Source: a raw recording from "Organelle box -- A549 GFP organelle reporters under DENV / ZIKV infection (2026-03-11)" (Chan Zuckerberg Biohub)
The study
Live A549 human lung adenocarcinoma cells, each well carrying one GFP-tagged organelle marker, were imaged in 3D every 6 hours on a spinning-disk confocal, either uninfected (two wells) or infected with Dengue or Zika virus. The collection allows organelles and cell shape to be compared across these conditions.

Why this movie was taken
It is one of 9 fields from the Dengue well (C6) with this marker; it was not chosen for what it shows and may be uneventful. Left panel: GFP-tagged GOLGA2, a Golgi marker, as a maximum projection that may not span the cells' whole depth; gamma 0.7, fixed contrast, brightest parts can saturate. Right panel: label-free phase of the same field, one plane, reconstructed from brightfield. Scale 0.353 µm per pixel. There are only 4 frames, at 0, 6, 12 and 18 h after the first; filming began a few hours after virus was added, exact delay and dose not given. No channel reports which cells are infected. Cells can move, divide or detach unseen between frames. Bleaching, drift and focus are uncorrected. Fields of one well may overlap and are not independent replicates.

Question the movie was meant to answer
Do the distribution and brightness of the Golgi marker, and the shape and number of the cells, change over 18 h in a Dengue-infected well, and does any change differ from uninfected or Zika-infected wells?

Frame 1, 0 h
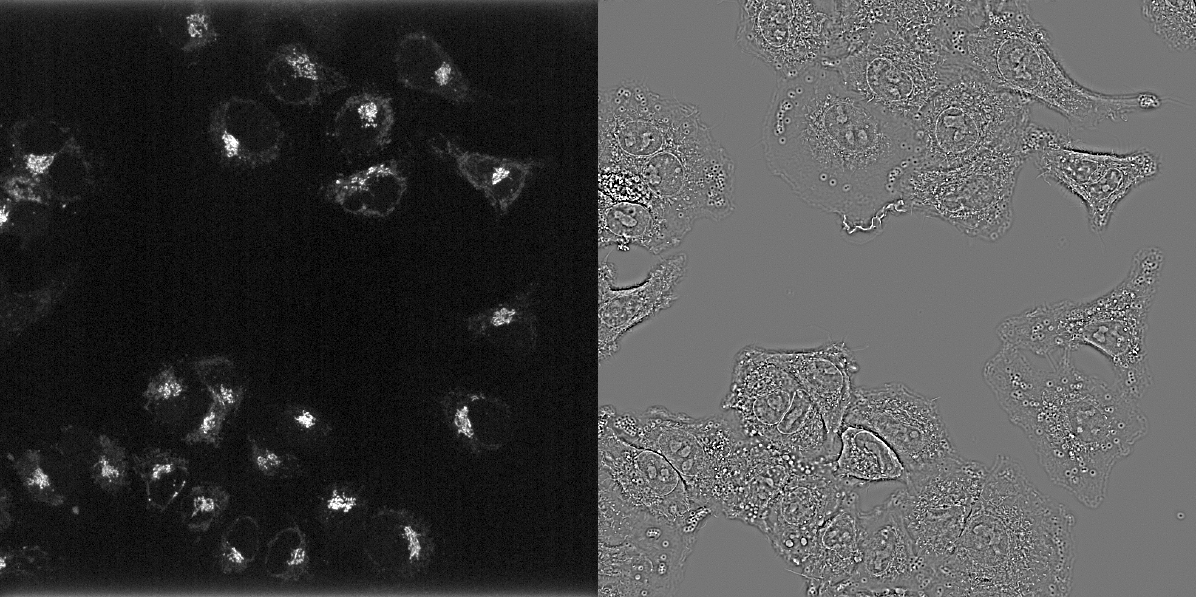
These A549 lung carcinoma cells run a secretory pathway in which proteins leave the ER and pass through the Golgi before reaching the surface. GOLGA2 (GM130) is a matrix protein on the cis-Golgi, where it helps tether incoming vesicles and link stacks into a ribbon; in other mammalian cells, dynein gathers that ribbon near the centrosome along microtubules. Dengue depends on this route: it replicates on remodelled ER, buds into the ER lumen and matures through the Golgi, where furin cleaves prM. The experiment asks whether that load disturbs the Golgi or the cells.

At this first time point, already hours after virus was added, the Golgi is largely intact. Most cells hold GOLGA2 in one compact, knotted cluster beside or over the nucleus, as expected of a centrosome-anchored ribbon. One cell in the upper island instead has its Golgi strung out as separate pieces along one side of an indented nucleus, which could reflect the cell cycle, stress or infection, or simply normal variation. A fainter haze surrounds many nuclei, perhaps GOLGA2 off the ribbon or autofluorescence. The cells lie flat in islands with open substrate between them, their cytoplasm full of granules or droplets, without widespread rounding. Nothing here identifies which cells are infected.

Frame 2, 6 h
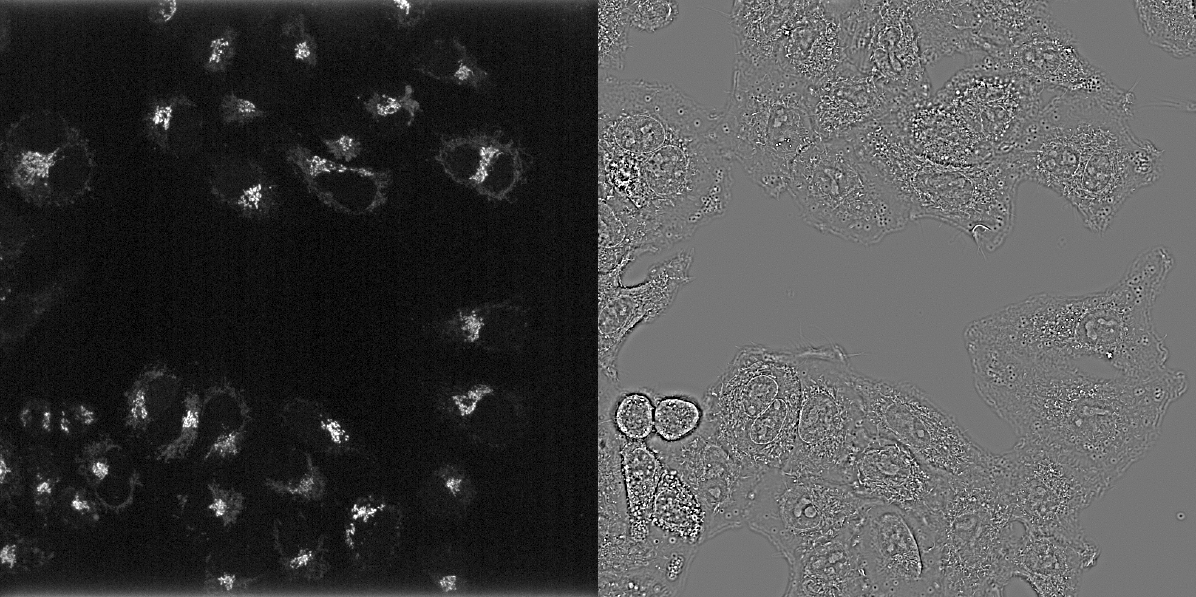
The culture is still dividing and its Golgi still reassembles after mitosis, so division has not stopped across this virus-exposed well, although nothing shows whether the dividing cell was infected. In the lower-left island, two touching rounded cells look like newly separated daughters, and each carries two small GOLGA2 clusters, making a row of four. In other mammalian cells, the Golgi disperses at mitosis and re-forms in telophase as two clusters per daughter, which later merge into one ribbon; this pair is probably caught at that step. Just below them, two cells have drawn in and look granular yet keep a compact Golgi each, which could be early stress or incomplete spreading after an earlier division.

Elsewhere the ribbon remains a compact juxtanuclear cluster. A cell in the upper island, possibly the one with the scattered Golgi at 0 h, now has a more continuous ribbon draped along its nucleus, arguing against progressive fragmentation there.

Cells are spreading and migrating: the long process at the upper right has withdrawn, the triangular cell, whose two nuclei share one Golgi between them, has flattened into the upper island, and the right-hand cells now meet the lower one. Without an infection reporter, this could equally be uninfected behaviour.

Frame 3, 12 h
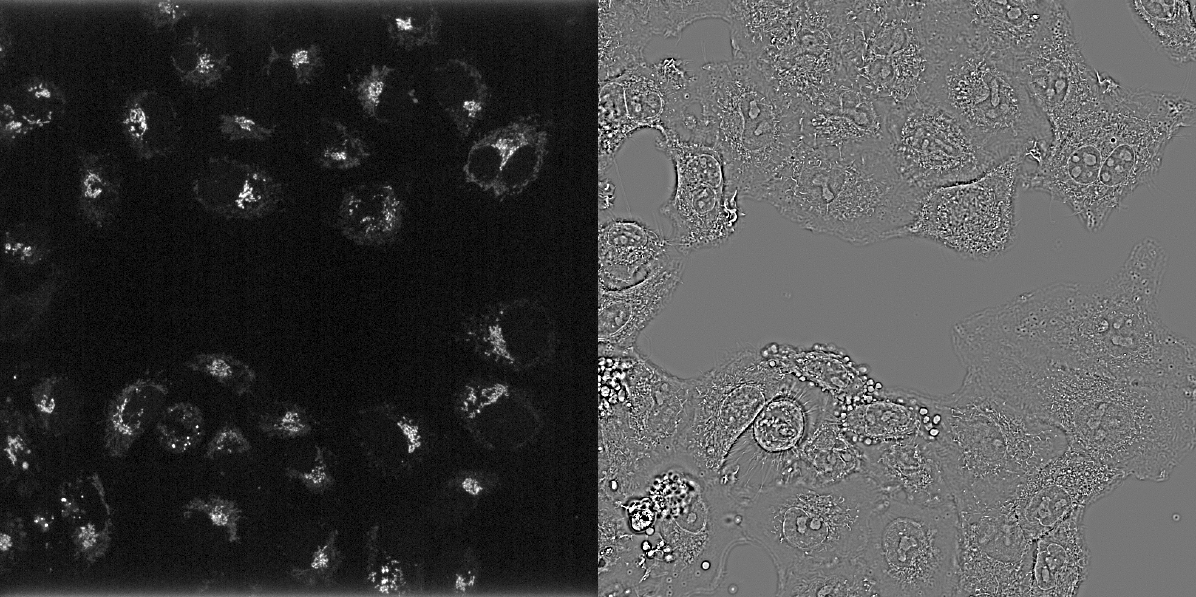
The culture is both dividing and losing cells, while most cells keep an organised Golgi. In the lower island, a newly rounded cell, tethered by fine retraction fibres, has lost its cluster; GOLGA2 is now haze and scattered dots. This fits mitotic Golgi disassembly, in which phosphorylated GM130 can no longer bind its vesicle-docking partner p115 (PMC4707255), although early death could look similar.

Two heaps of vesicles are probably dying cells. One, with a dense fragment and stray GOLGA2 spots, lies over a flat cell where the two contracted, granular cells stood at 6 h, so one of those may have died. The other is at the left edge, close to where the rounded pair had been. A flat cell with a compact Golgi now occupies the pair's place, so at least one daughter probably respread, but the fate of both cannot be followed.

Two neighbouring cells are ringed by surface blebs yet keep compact Golgi, suggesting cortical contractility, perhaps postmitotic spreading or early stress. In the upper island, a contracted cell has GOLGA2 scattered in pieces around its nucleus, perhaps the cell with the draped ribbon at 6 h; if so, my case against fragmentation weakens. Ribbon unlinking before mitosis, stress and infection all remain possible.

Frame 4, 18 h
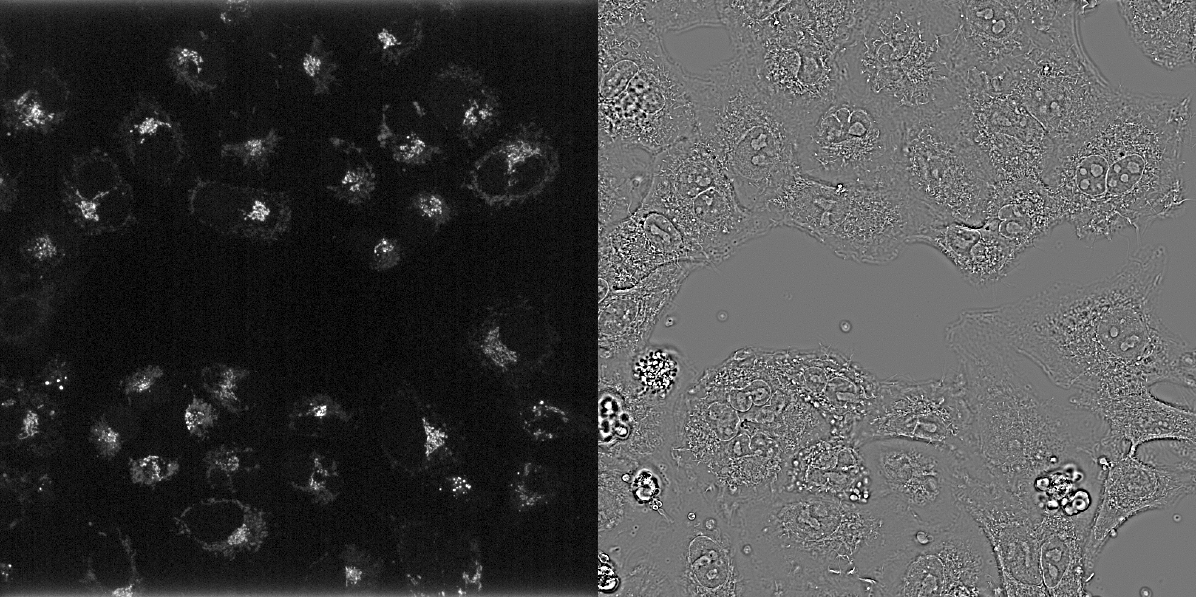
Both division and death have continued, and the Golgi tracks each. In the upper island, where one contracted cell held scattered GOLGA2 at 12 h, two smaller neighbours now each carry a compact cluster. They are probably its daughters, so I now read the earlier scattering as ribbon unlinking before mitosis, known from G2 cells (PMC9263219), more likely than infection damage. The rounded cell in the lower island has also gone, leaving flat cells with compact Golgi, so it probably divided. Blebbing there has largely subsided, though one cell still carries blebs along its margin.

More cells are dying: about four vesiculated bodies now lie at or near the left edge, and a new one lies in the lower right island, where a compact Golgi sat at 12 h, although cells have shifted enough that its parent is uncertain. Bright GOLGA2 dots remain in some. In other apoptotic cells, caspases cleave golgins, releasing GM130 from the Golgi, and the organelle breaks up (PMC4707255). Nearby, two retracting cells joined by a thin process both hold GOLGA2 in patches, from stress, approaching mitosis or incomplete reassembly after a division.

Most survivors keep organised ribbons, so no culture-wide Golgi collapse is evident. Three uninfected fields show no such build-up of vesiculated bodies by this time, whereas a second Dengue field and a Zika field do. The deaths may therefore reflect infection, but these few fields cannot prove it and no marker shows that the dying cells were infected.

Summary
Secretory cargo leaves the ER and crosses the Golgi, whose cis face is organised partly by GOLGA2. In other mammalian cells, dynein gathers the ribbon near the centrosome, and mitosis takes it apart and rebuilds it. Dengue particles bud into the ER and mature through this same route.

At 0 h most A549 cells held one compact juxtanuclear GOLGA2 cluster. At 6 h two rounded cells, probably new daughters, carried two small clusters each, while neighbours spread and islands merged. At 12 h a rounded, probably mitotic cell had dispersed GOLGA2, and another cell in the upper island held a scattered Golgi. By 18 h flat or smaller cells with compact clusters occupied both places, so both probably divided and rebuilt their ribbons, though the six-hour gaps hide the divisions themselves. Two cells blebbed at 12 h and blebbing had largely subsided by 18 h. Two heaps of vesicles, probably dying cells, appeared by 12 h and about five such bodies were present at 18 h. Most surviving cells kept an organised Golgi, though two retracting cells had patchy GOLGA2 at 18 h.

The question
GOLGA2 distribution changed in individual cells, mainly around probable division (6, 12 and 18 h) and death (12 and 18 h), but most clusters stayed juxtanuclear. Cells spread from roughly 65% to 88% of the field, and detectable Golgi clusters away from its borders rose from 22 to 30. Three uninfected fields also filled in and gained clusters (13 to 19, 19 to 25 and 16 to 20), so growth and spreading are not particular to Dengue. Clusters dimmed by about 29%, but one uninfected field fell by about 26% while the other two rose; bleaching, focus or flattening could contribute, so I draw no conclusion about expression.

Two differences are suggestive. Vesiculated bodies accumulated here, in a second Dengue field and in a Zika field, but not in the uninfected ones. Golgi clusters became tighter in all three uninfected fields (median radius of gyration 2.8–3.8 µm at 0 h, 2.4–2.9 µm at 18 h) but stayed near 3.3 µm here and in the other Dengue field; the Zika field ended at 2.9 µm. Fixed brightness thresholds, cell density and few fields limit this comparison. In Vero and BHK-21 cells infected with Dengue or Zika, GM130 was expanded or dispersed at 48 h (PMC8648732), so a mild loosening is plausible and the film may end before a full response. Without an infection reporter, none of this can be assigned to Dengue in any cell.

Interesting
Some cells appear binucleate, with one Golgi between or beside the nuclei: one at the left edge at 0 and 6 h, with a similar cell slightly inward at 12 and 18 h, and one at the right of the upper island at all four times, first as the triangular cell. Both conditions were therefore present when filming began. Failed cytokinesis or fusion could cause this, and pooled centrosomes could hold a shared Golgi. A Zika field has a similar cell, so I see no link to Dengue. Membrane and centrosome labels would test it.

Round droplets crowd many cell margins at 0 h and are sparser by 12 to 18 h. Many are dark-centred in phase, unlike the bright nucleoli and blebs, which fits fluid-filled endocytic vacuoles better than dense lipid droplets, although focus can invert this contrast. Similar droplets line cells at 0 h in an uninfected and a Zika field and thin out in the imaged Zika cell, so recovery from handling is as likely as the lipid droplet breakdown reported in Dengue infection (PMC3185800). Confidence is low; lipid dye and dextran uptake would separate these.

Probable dying bodies retain bright GOLGA2 dots at 12 and 18 h. These may be Golgi fragments, GFP in lysosomes or autofluorescence. I am confident of the dots, not their identity; caspase reporters, lysosomal dye, untagged cells and viral-antigen staining would help.

